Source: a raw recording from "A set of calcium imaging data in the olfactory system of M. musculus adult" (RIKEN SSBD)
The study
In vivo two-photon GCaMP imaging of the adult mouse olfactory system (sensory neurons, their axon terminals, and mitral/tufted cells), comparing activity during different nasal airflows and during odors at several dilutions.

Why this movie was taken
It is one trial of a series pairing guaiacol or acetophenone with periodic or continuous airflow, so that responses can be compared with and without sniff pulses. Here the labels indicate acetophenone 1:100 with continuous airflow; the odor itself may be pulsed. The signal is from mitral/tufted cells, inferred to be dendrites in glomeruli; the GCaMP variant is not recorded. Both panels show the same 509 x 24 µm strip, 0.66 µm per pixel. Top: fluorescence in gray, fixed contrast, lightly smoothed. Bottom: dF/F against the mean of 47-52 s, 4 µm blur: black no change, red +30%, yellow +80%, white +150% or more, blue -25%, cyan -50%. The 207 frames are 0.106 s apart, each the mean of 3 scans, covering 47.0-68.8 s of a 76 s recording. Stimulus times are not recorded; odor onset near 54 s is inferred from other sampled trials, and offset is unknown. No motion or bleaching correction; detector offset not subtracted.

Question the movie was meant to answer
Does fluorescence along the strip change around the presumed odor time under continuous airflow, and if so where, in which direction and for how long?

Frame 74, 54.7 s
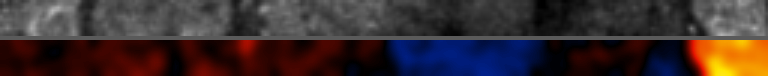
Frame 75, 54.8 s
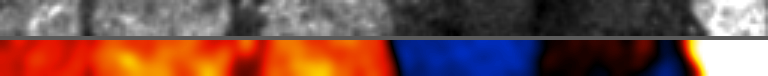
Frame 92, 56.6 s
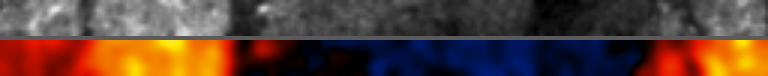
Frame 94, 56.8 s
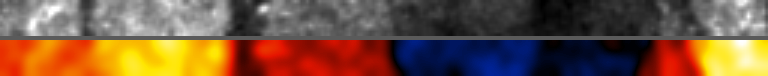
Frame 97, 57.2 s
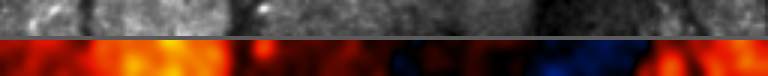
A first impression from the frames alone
Two adjoining patches behave as a slow mirror pair through odor and after it. At 54.7-54.8 s the dim stretch is faintly raised while part of the narrow patch is slightly low. The narrow patch then rises slowly to about +30% by 55.9 s while the dim stretch starts to sink from about 55.2 s. The patch stays up and the stretch stays down until about 61.5 s. Near 61.6-61.8 s the stretch is released as the patch fades, and afterwards the signs reverse: patch about -8%, stretch about +8 to +12%, with a sharp border. The release does not coincide with the silence of the end tufts near 61 s, but with the decline of the slow units (narrow patch and the burster's left neighbor). This suggests that sustained inhibition of the stretch follows the slow channels rather than the strongest tuft. Stray light from the far-right tuft would raise the nearer patch first, which is not seen. The initial opposite signs are weak and could be noise; the later ones are clear.

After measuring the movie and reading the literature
Neighbouring smell units swap signs after odor
Two neighbouring patches of a mouse's olfactory bulb changed in opposite directions during one odor in 3 of 3 trials and swapped signs seconds later in 2 of 3, but their timing did not stay matched between trials, so one controlling the other is not shown.

The causal claim cannot be tested in these data: nothing was silenced, and there is one pair in one field, with three acetophenone trials.

What is seen: next to the brightest unit lies a narrow patch, and next to it a dim stretch. During acetophenone the patch rises and the stretch falls in 3 of 3 trials (+22/-5.9, +19/-7.1, +28/-6.4%). Seconds after odor the signs are swapped in 2 of 3, both with continuous airflow. In the third, with periodic airflow, the whole strip is low; relative to four other regions the stretch is +2.0 and the patch -4.4, so a swap may be masked. The first reader's description of movie 73 therefore stands, including the stretch's release at 61.60 s, near the slow units' decay (61.71 and 61.82 s) and not the tuft's (60.76 s).

The reading that the slow units hold the stretch down holds in 1 of 3 trials. In 74 the stretch is released at 60.97 s with the patch at 21.6%, a level at or above that of 24 of 40 odor frames in which the stretch stayed down; in 76 there is no release step although patch and left neighbour decay. Guaiacol, 2 of 2 trials, excites the stretch above +130% and leaves the patch at +4 to +5%. These are differently tuned units, not an obligatory pair. Nor is the mirror continuous: in 73 both are below baseline at 62.5-63.7 s.

Against my reading: all three units are earlier in 74 than in 73, with 76 last, so rank order agrees with covariation. Detrended traces are anticorrelated during odor in 3 of 3 trials, but weakly once the 0.6 s rhythm is averaged out (-0.04, -0.29, -0.22). A partial shared influence remains possible. I withdraw my earlier rule that excited units undershoot and lowered ones rebound: it holds in 12 of 21 excited unit-trials.

Could processing have produced it? The 3-scan averaging and 4 um blur can smear the border (4.6 um apart in the two epochs) but not a sign across some 60 um. Offset alters percentages, not signs. In-plane shift is at most 0.8 um where measurable; axial motion was not measurable. Stray light is bounded by the patch's +4 to +5% between two near-clipped neighbours.

Inverted after-responses in mouse mitral/tufted glomeruli are published (PMC13066794); lowered signals often come with reduced input (PMC8059884); inhibition is sparse and not ordered by distance (PMC6367436). The likely source paper could not be read. Only the abrupt, variably timed release is left, and it stands clear of other jumps in one trial.

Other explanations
1) Slow units hold the stretch down (first reader). For: timing in 73; rank order over 3 trials. Against: 74 and 76 as above, 2 of 3 trials; and in guaiacol left neighbour (+123, +107) and stretch are high together, though strong drive could mask inhibition. As the sole cause about 8%; as one partial influence about 15%.
2) Strongest tuft or odor offset sets the release. For: 74 (stretch 60.97 s, tuft half 60.65 s). Against: 73 (0.8 s late) and 76 (no step). Sole rule about 5%.
3) Stray light, or a detector shadow beside the bright tuft. Against: in guaiacol the patch lies between two neighbours near the +150 display limit and shows only +4 to +5, which bounds positive spill there; in 73 the stretch stays low at 61.0-61.5 s with the tuft dark. Below 3%.
4) Focus shift. In-plane at most 0.8 um; sign spans about 60 um of stretch, not a rim. Axial shift cannot be measured. About 5%.
5) Drift. In 76 four other regions average -5.3 late; relative to them stretch is +2.0 and patch -4.4, so a swap there may be masked. In 73 and 74 the others average +1.5 and +1.1 and the swap remains (+7.4/-10.3, +6.7/-10.5). Drift does not explain those two.

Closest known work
Nearest: PMC13066794 (opened, passages): mouse mitral/tufted glomerular dendrites; ON and OFF responses anticorrelated, inverted OFF responses lasting seconds, acetophenone among the odors. Same: sign inversion after odor. Differs: population analysis, not an adjacent pair under controlled airflow. Left as new: only the abrupt release at variable delay, in 2 trials.
PMC8059884 (opened, passages): mitral/tufted suppression nearly always accompanied by reduced glutamate signal, little evidence for lateral or feedforward inhibition.
PMC6367436 (opened, passages): inhibitory spots sparse (about 5%), randomly spread, rate roughly constant to 1 mm.
PMC11908152 (opened, passages): more excitation goes with more suppression in subsets of glomeruli.
PMC3610170 (opened, passages): mitral/tufted population imaging; passages do not address this.
PMC7335155 (opened, passages): antagonism and inhibitory responses in sensory neurons.

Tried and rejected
General rule 'excited units undershoot, lowered units rebound': withdrawn. Counting units at +19% or more during odor, only 12 of 21 unit-trials are later more than 2 cycle-SDs below baseline (left neighbour 5/5, patch 3/3, stretch 2/2, but left end 1/5, tuft 1/5, mid 0/1). Of lowered units, stretch rebounds in 2 of 3 and mid marginally in 1 of 4.
Slow correlations around release (60.3-63 s), stretch with patch: -0.24, +0.55, +0.77; inconsistent. The bootstrap interval for release time treats frames as independent and is too narrow; not relied on.
Gray-panel amplitudes (patch near +100%) not used, probably inflated by a subtracted black level. Registration on right landmarks failed in 77 and 79 during odor and was discarded.

